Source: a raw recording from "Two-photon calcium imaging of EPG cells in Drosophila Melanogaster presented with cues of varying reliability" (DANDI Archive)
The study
The authors image EPG neurons, the head-direction (compass) cells of the Drosophila central complex, in head-fixed flies walking on an air-supported ball, with a visual stripe and/or wind as direction cues. They ask how cue reliability shapes the head-direction signal, and how cues are combined and learned.

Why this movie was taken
It is an open-loop trial, in which a bright stripe rotates around the fly regardless of its turns; stripe speed, direction and position are not in the file. Adult female, fly 63, 60D05/GCaMP7f (brighter with calcium, a proxy for activity). The protocerebral bridge runs across the frame; each half maps the full circle of directions. Top: fluorescence, two-photon mean of 12 planes. Bottom: rise above each pixel's 20th percentile in the clip; leftover brain movement also shows there. 138 frames, 0 to 29.88 s, about 0.22 s apart, two volumes averaged per frame. Motion-corrected in plane, smoothed, fixed contrast; view may be rotated or mirrored; scale not recorded. Ball heading (sampled to 27 s): turning until about 4 s, nearly constant until 13 s, then turning again, mostly in the negative direction, to -394 degrees.

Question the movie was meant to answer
Where along the bridge is EPG activity, and does its position or strength change over time, with the fly turning or not, while the stripe rotates independently?

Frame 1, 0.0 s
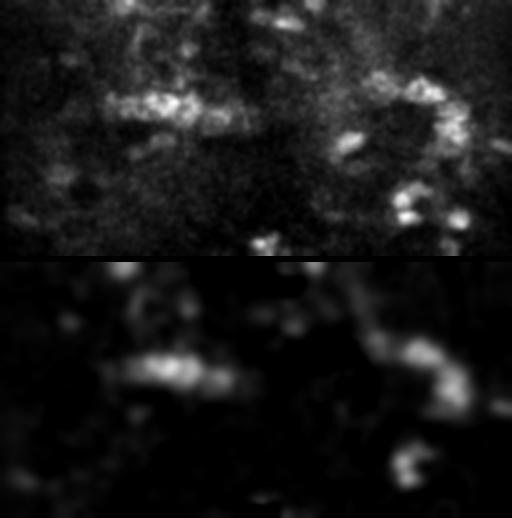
The EPG neurons, the fly's compass cells, currently hold one active patch in each half of the protocerebral bridge. One lies along the middle to inner part of one arm, and the other sits where the opposite arm bends outward and down. The same segments are bright in raw GCaMP7f fluorescence and in the rise above baseline, so this is elevated calcium and not just dense labelling. Two patches are expected for a single heading, because each half maps the full circle.

From other work, each EPG neuron takes its input in a wedge of the ellipsoid body and sends its output to one bridge glomerulus (PMC5440168). Recurrent excitation and broad inhibition keep one bump alive; whether the inhibition comes mainly from Δ7 neurons or from ring neurons is still debated (PMC10353971). PEN neurons shift the bump when the fly turns, while ring neurons bring in visual and wind cues through plastic inhibitory synapses that can anchor it (PMC12724720).

Here the stripe rotates regardless of the fly's turns, setting vision against self-motion. The ball record shows a net turn of only about 4 degrees in this first second, though quicker turns could fall between its one-second samples. One frame cannot show whether the bump moves, or which signal it follows. The hook-shaped bright profile below the bent arm is probably a cell body or a looping neurite, so it should not be read as a bridge position.

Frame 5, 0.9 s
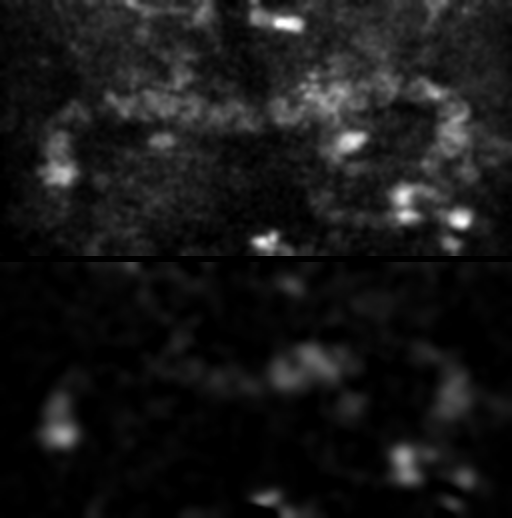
The EPG compass is changing its heading estimate quickly, by perhaps a third to half of the circle in under a second. The old patches hold until about 0.2 s, then dim. By 0.7 s calcium rises at the outer tip of the first arm and the inner part of the bent arm, and by 0.9 s these are the main active glomeruli there.

Before fading, the remaining activity leans toward the midline in one arm and outward in the other. With wrap-around at the ends of each half, both halves agree on one direction around the circle, so the ring is probably rotating its bump. The old patches fade largely in place, partly because GCaMP7f decays slowly, so a jump remains possible.

The new patches are weaker, perhaps because inhibition suppresses the old site before recurrent excitation rebuilds the new one, or because the indicator lags. The ball heading changes by only about 4 degrees over this first second, far too little for turning-driven PEN input to carry the bump this far at normal gain. The moving stripe is therefore the likelier cause, unless fast turns that cancelled out went unsampled.

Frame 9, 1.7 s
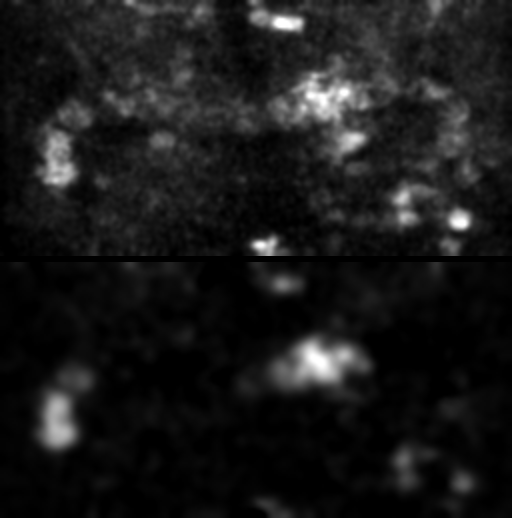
The EPG ring has consolidated its new heading estimate and is now shifting it gradually. Both new patches strengthen through about 1.3 to 1.5 s, while the last activity at the outward bend of the bent arm fades almost to baseline. One bump per half therefore wins, as expected if recurrent excitation builds the new site while broad inhibition silences its rival. GCaMP7f summing calcium over a slower-moving bump could also make it look stronger.

In the first arm, activity spreads from the outer tip inward, recruiting the next glomerulus toward the midline. In the bent arm, the patch's inner edge weakens by 1.7 s as glomeruli farther from the midline switch on. The halves thus move together: the leading edge gains a glomerulus, while the centre of the bump moves about 15 to 20 degrees, under half a glomerulus if the usual 45-degree spacing holds.

This is the same direction inferred earlier, which favours rotation over a jump, now at a slower pace. The fly turns by only about 20 degrees here, a similar amount, so PEN drive and the moving stripe remain inseparable.

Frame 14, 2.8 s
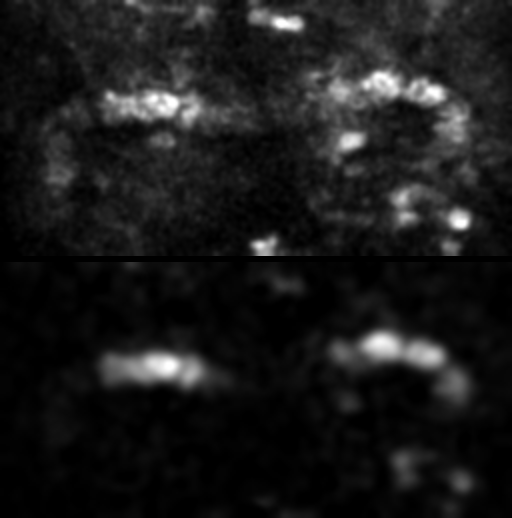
The EPG compass abruptly changes its heading estimate again. Both old patches hold through 2.0 s; at 2.2 s calcium is weaker and spread along nearly the whole bridge, and by 2.4 s new patches dominate in the middle of the first arm and the outer half of the bent arm, before its bend. They sharpen and hold through 2.8 s, while the old sites fade.

This is a shift of perhaps a third of the circle within about 0.4 s. The diffuse stage could be a brief competition in which old and new sites coexist until recurrent excitation and Δ7 inhibition restore one winner, or a fast sweep blurred by frame averaging and slow GCaMP7f decay. Because glomeruli on both sides of the old patches glow, the direction is uncertain, which weakens my earlier preference for rotation.

The bump is now near its 0 s position, perhaps after almost a full circuit. PEN drive or the moving stripe could cause this, since the fly is still turning.

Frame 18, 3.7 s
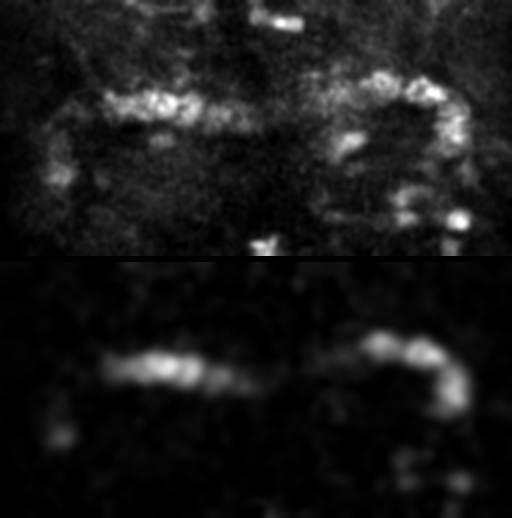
The EPG bump is drifting gradually again, then starts to spread around the ring. From 2.8 to 3.5 s, calcium in the first arm shifts toward the midline, while in the bent arm the inner glomeruli dim and those at the bend strengthen. Both halves therefore move in the same direction around the circle, by roughly half to one glomerulus.

At 3.7 s both patches weaken, the first arm's trail reaches farther inward, and its outer tip switches on, with only a faint rise in the inner bent arm. Because the ends of each half represent neighbouring directions, this is what a bump about to wrap around would produce. It resembles the sequence before the 0.9 s shift, which restores some support for rotation, although a competing bump forming at a new site would look similar this early.

Inhibition from the newly active neurons could be lowering the old peak. The fly is still turning, but its heading has reversed: it rose by about 20 degrees between 1 and 2 s and has fallen by about 70 degrees since. The bump creeps in the same sense in both periods, which argues against turning-driven PEN input and leaves the stripe as the likelier driver.

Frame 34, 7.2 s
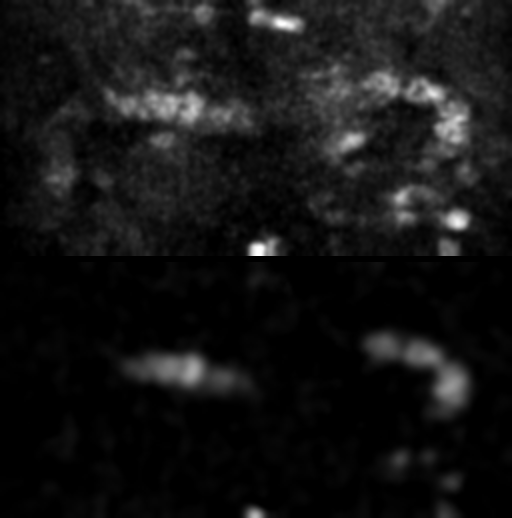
The EPG bump completes another lap around the ring although the fly has almost stopped turning, so turning-related PEN drive is now an unlikely main cause. The rotating stripe, acting through ring neurons, is the likelier driver, though its position is not recorded.

Between 3.7 and 4.8 s calcium passes step by step around the bend of the bent arm and through the midline end of the first arm to the outer tip and the inner bent arm. This sweep covers some 150 degrees with neighbouring glomeruli lighting in turn, so here the bump visibly travels instead of jumping. Through 5.5 s it creeps inward from the tip and outward along the bent arm, then shifts within about 0.4 s to the middle of the first arm and the outer bent arm. By 7.2 s it is back near its 3.7 s position.

This repeats the earlier sequence about 3.5 s later, roughly 100 degrees per second on average, supporting rotation over unrelated jumps and suggesting that the stripe was already steering the bump during turning. The recurring slow and fast phases could reflect uneven cue anchoring or stepped stripe motion.

Calcium is weaker on this lap: the mid-bridge patches peak at little more than half their level one lap before. In other work EPG bump intensity, but not width, grows with turning speed (PMC5440168), which may explain this.

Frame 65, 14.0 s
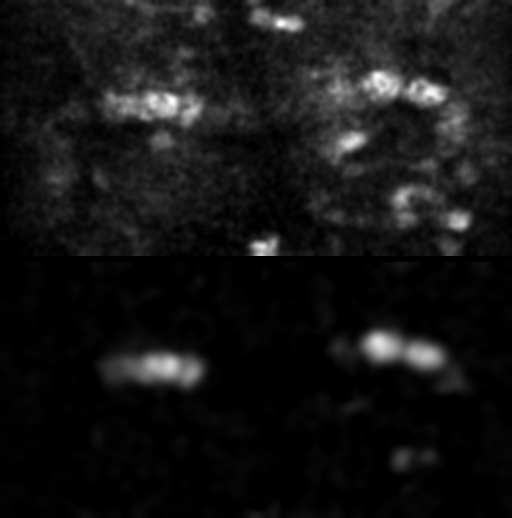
The compass loses strength while the fly barely turns, yet its weak heading estimate keeps moving, so bump strength and bump movement seem to be controlled separately. From 7.4 to 8.5 s calcium sweeps around the bend and the midline end of the first arm to the outer tip and the inner bent arm, so the bump again visibly wraps in the usual direction. It then hops to mid-bridge at about 9.7 s. Each visit to a site is weaker than the last: the tip falls to about half its 5 s peak by 8.9 s, and the mid-bridge patches to about half their 6.3 s peak by 10 to 11 s. Activity nearly vanishes at about 12 s and returns faintly at the tip and the inner bent arm from 12.2 to 13.1 s. The lap time of about 3.8 s is kept, but this last passage is too dim to follow. The unbroken rhythm without turning strengthens the case that the stripe steers the bump.

After turning resumes at about 13 s, activity is still near baseline at 13.5 s, but by 14.0 s both mid-ring patches are strong and compact. Most other bright profiles stay steady, arguing against a focus change. Walking-related excitation, perhaps through PEN neurons or neuromodulation, probably restores the gain, while stripe-driven ring-neuron inhibition selects the position. Forward walking is not recorded, so turning itself may not be the trigger.

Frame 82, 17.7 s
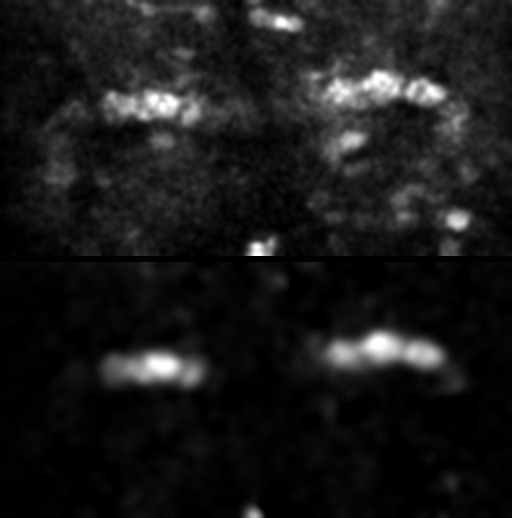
The EPG bump now swings back and forth instead of circling, while the ring keeps the strength it regained when the fly began turning. From 15.0 s activity backs up in both halves. In the bent arm it moves from the outer half through the next inner glomerulus to the innermost ones by 16.1 s; in the first arm the glomerulus just outside the patch lights first, then the outer tip. The midline end of the first arm and the bend, through which earlier wraps passed, stay almost silent. Between 17.0 and 17.7 s the bump goes forward again through the same glomeruli to its 14.0 s position. It has therefore returned after about the usual lap time without going round the ring, so return times alone do not prove full laps.

The outer tip and the inner bent arm, only faint at 12.2 to 13.1 s, are strong at 16.4 to 17.0 s. This supports a gain tied to behavioural state, although calcium dips and spreads at 15.7 s while the bump changes position.

A stripe passing steadily round the fly should pull the bump onward, so this reversal needs another cause. The stripe might have reversed, turning-driven PEN input might oppose it, or the ring might have settled toward the new site by the other route when the stripe was about half a circle away.

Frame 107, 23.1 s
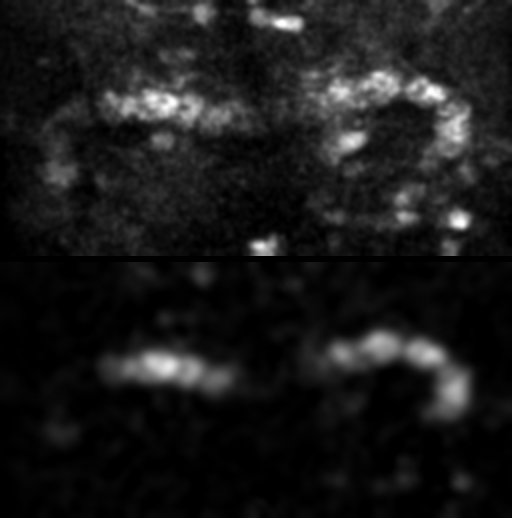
The EPG ring keeps alternating at full strength between its two main sites, at about the same pace as when the fly barely turned, although the fly turns far and in both directions. This strengthens the case that the stripe sets the timing. From the mid-bridge patches at 17.7 s, activity creeps toward the bend, recruiting the inner part of the first arm by 19.0 s. It becomes broad and weak by 19.4 to 19.6 s and relocates to the first arm's outer tip and the inner bent arm by 19.8 s. It creeps onward from the tip by 20.7 s, passes forward to mid-ring by 21.4 s and advances around the bend by 22.7 s. The 23.1 s pattern closely matches 19.2 s, 3.9 s earlier.

The route from mid-ring to tip is not clear here. At 19.4 to 19.6 s glomeruli on both flanks of the old patch glow together, those ahead at the bend and those behind in the inner bent arm. At 23.1 s the inner bent-arm glomeruli rekindle while the bend is still active and the tip switches on. The bump may hop about half a circle at this stage, so that old and new sites coexist until one wins, perhaps because the stripe passes where its ring-neuron input is weak. Fast motion blurred by averaging could look similar, and a complete lap cannot be confirmed.

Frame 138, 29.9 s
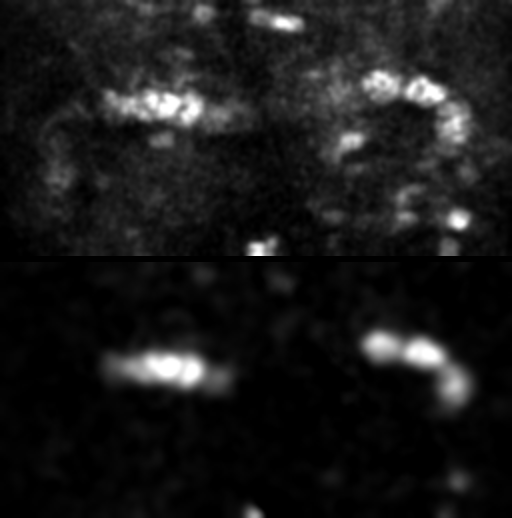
The EPG ring finishes the clip in the rhythm it has kept throughout, returning its bump to the same place about every 3.8 s. From mid-bridge at 23.1 s activity hops, by an unresolved route, to the first arm's outer tip and the inner bent arm by 23.8 s, and passes forward to mid-bridge by 25.1 s. The next wrap is clearer: strong mid-ring patches at 26.2 s advance around the bend by 26.6 s and pass through the midline end of the first arm at 26.8 to 27.3 s, with neighbouring glomeruli lighting in turn, to reach the tip and the inner bent arm by 27.5 s. They creep onward until 28.6 s, shift quickly to mid-ring by 29.0 s, and match 26.2 s again at 29.9 s.

From 14.0 to 27.0 s the bump went through about 3.5 such cycles, whereas recorded heading changed by about 300 degrees, with several reversals. Self-motion at normal gain therefore probably cannot set this pace, which favours the stripe. Slow and fast phases recur at fixed ring positions, suggesting uneven ring-neuron input, though irregular stripe motion or bridge geometry could contribute.

A profile above the bridge near the midline brightens whenever the bump holds the tip and inner-arm site, from 23.3 to 24.9 s and again from 27.3 to 28.6 s, and dims in between. It is probably an EPG cell body or neurite tuned to that direction. Turning after 27 s is unrecorded, so behaviour cannot be linked to this last cycle.

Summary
EPG neurons hold the fly's heading estimate as one bump of activity on a ring, seen as one GCaMP7f patch in each half of the bridge. In other work, recurrent excitation and broad inhibition sustain this bump, PEN neurons shift it during turns, and ring neurons let visual cues anchor it.

Here the bump alternated between two main sites about 140 to 160 degrees apart, creeping forward by 30 to 50 degrees at each and changing site within about 0.4 to 1 s. The middle of the first arm switched on near 2.2, 5.9, 9.8, 13.7, 17.3, 21.0, 24.8 and 28.6 s, about every 3.8 s. Some cycles were visibly full laps, with a wrap through the bend and the midline end of the first arm near 0.7, 4.2, 8 and 27 s. At 15 to 16 s the bump instead backed up and then returned, and near 19.5 and 23.3 s its route could not be resolved. The rhythm continued whether or not the fly turned, so the rotating stripe probably drove it.

Bump strength behaved differently. It was high while the fly turned (to about 4 s), little more than half by 6 to 7 s, about a third by 10 to 11 s, almost nothing at 12 s, and strong again from about 14 s, soon after turning resumed. It then recovered fully on each cycle after brief dips during the changes of site. The circuit thus seems to set the direction it represents and the gain of that representation by partly separate means.

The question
The movie partly answers the question. Activity always occupies matching positions in the two halves, alternating between mid-bridge patches (0.0, 7.2, 17.7, 29.9 s) and the first arm's outer tip with the inner bent arm (1.7 s). Position changes continually, and the timing hardly depends on turning: the interval from 4 to 13 s is the same as before and after. Strength changes with turning, clearest at 7.2 and 10 to 12 s against 14.0 s onward. The movie cannot prove stripe tracking, because stripe position is not recorded and one cycle included a reversal. Nor can it separate turning from general walking or arousal, because there is only one low-turning bout. In another open-loop trial of the same fly the bump was also weaker on average during a still bout and stronger after it, but it partly recovered without turning, so turning is not the only influence.

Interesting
1. EPG gain falls over several seconds after turning stops but recovers within about a second of its return. This could reflect slow loss of PEN or modulatory drive; in other work EPG bump intensity grows with turning speed and falls when PEN output is blocked (PMC5440168). I am fairly sure of the asymmetry here, less of the cause. Many stops, with forward speed recorded and PEN neurons silenced, would test it.

2. The bump dwells at two ring sites and crosses between them quickly, usually forward but once backward. In the other trial of this fly, where a cycle took about 17 s, it dwelt at nearly the same two sites. The sites therefore probably belong to this fly's ring or its visual map and not to the stripe's speed. Uneven ring-neuron weights could make the bump partly hop between them. I am fairly sure of the pattern, less of the cause, because blur, slow indicator decay and irregular stripe motion could contribute. Faster imaging of the ellipsoid body with the stripe position logged, and reversed rotation, would test it.

3. A profile above the bridge near the midline brightens on the visits to the tip and inner-arm site, and does so even more clearly in the other trial of this fly, while other bright profiles do not follow the bump. It is probably an EPG cell body or neurite tuned to that direction. I am fairly confident of the tuning and less of the identity; tracing it by photoactivation would test this.

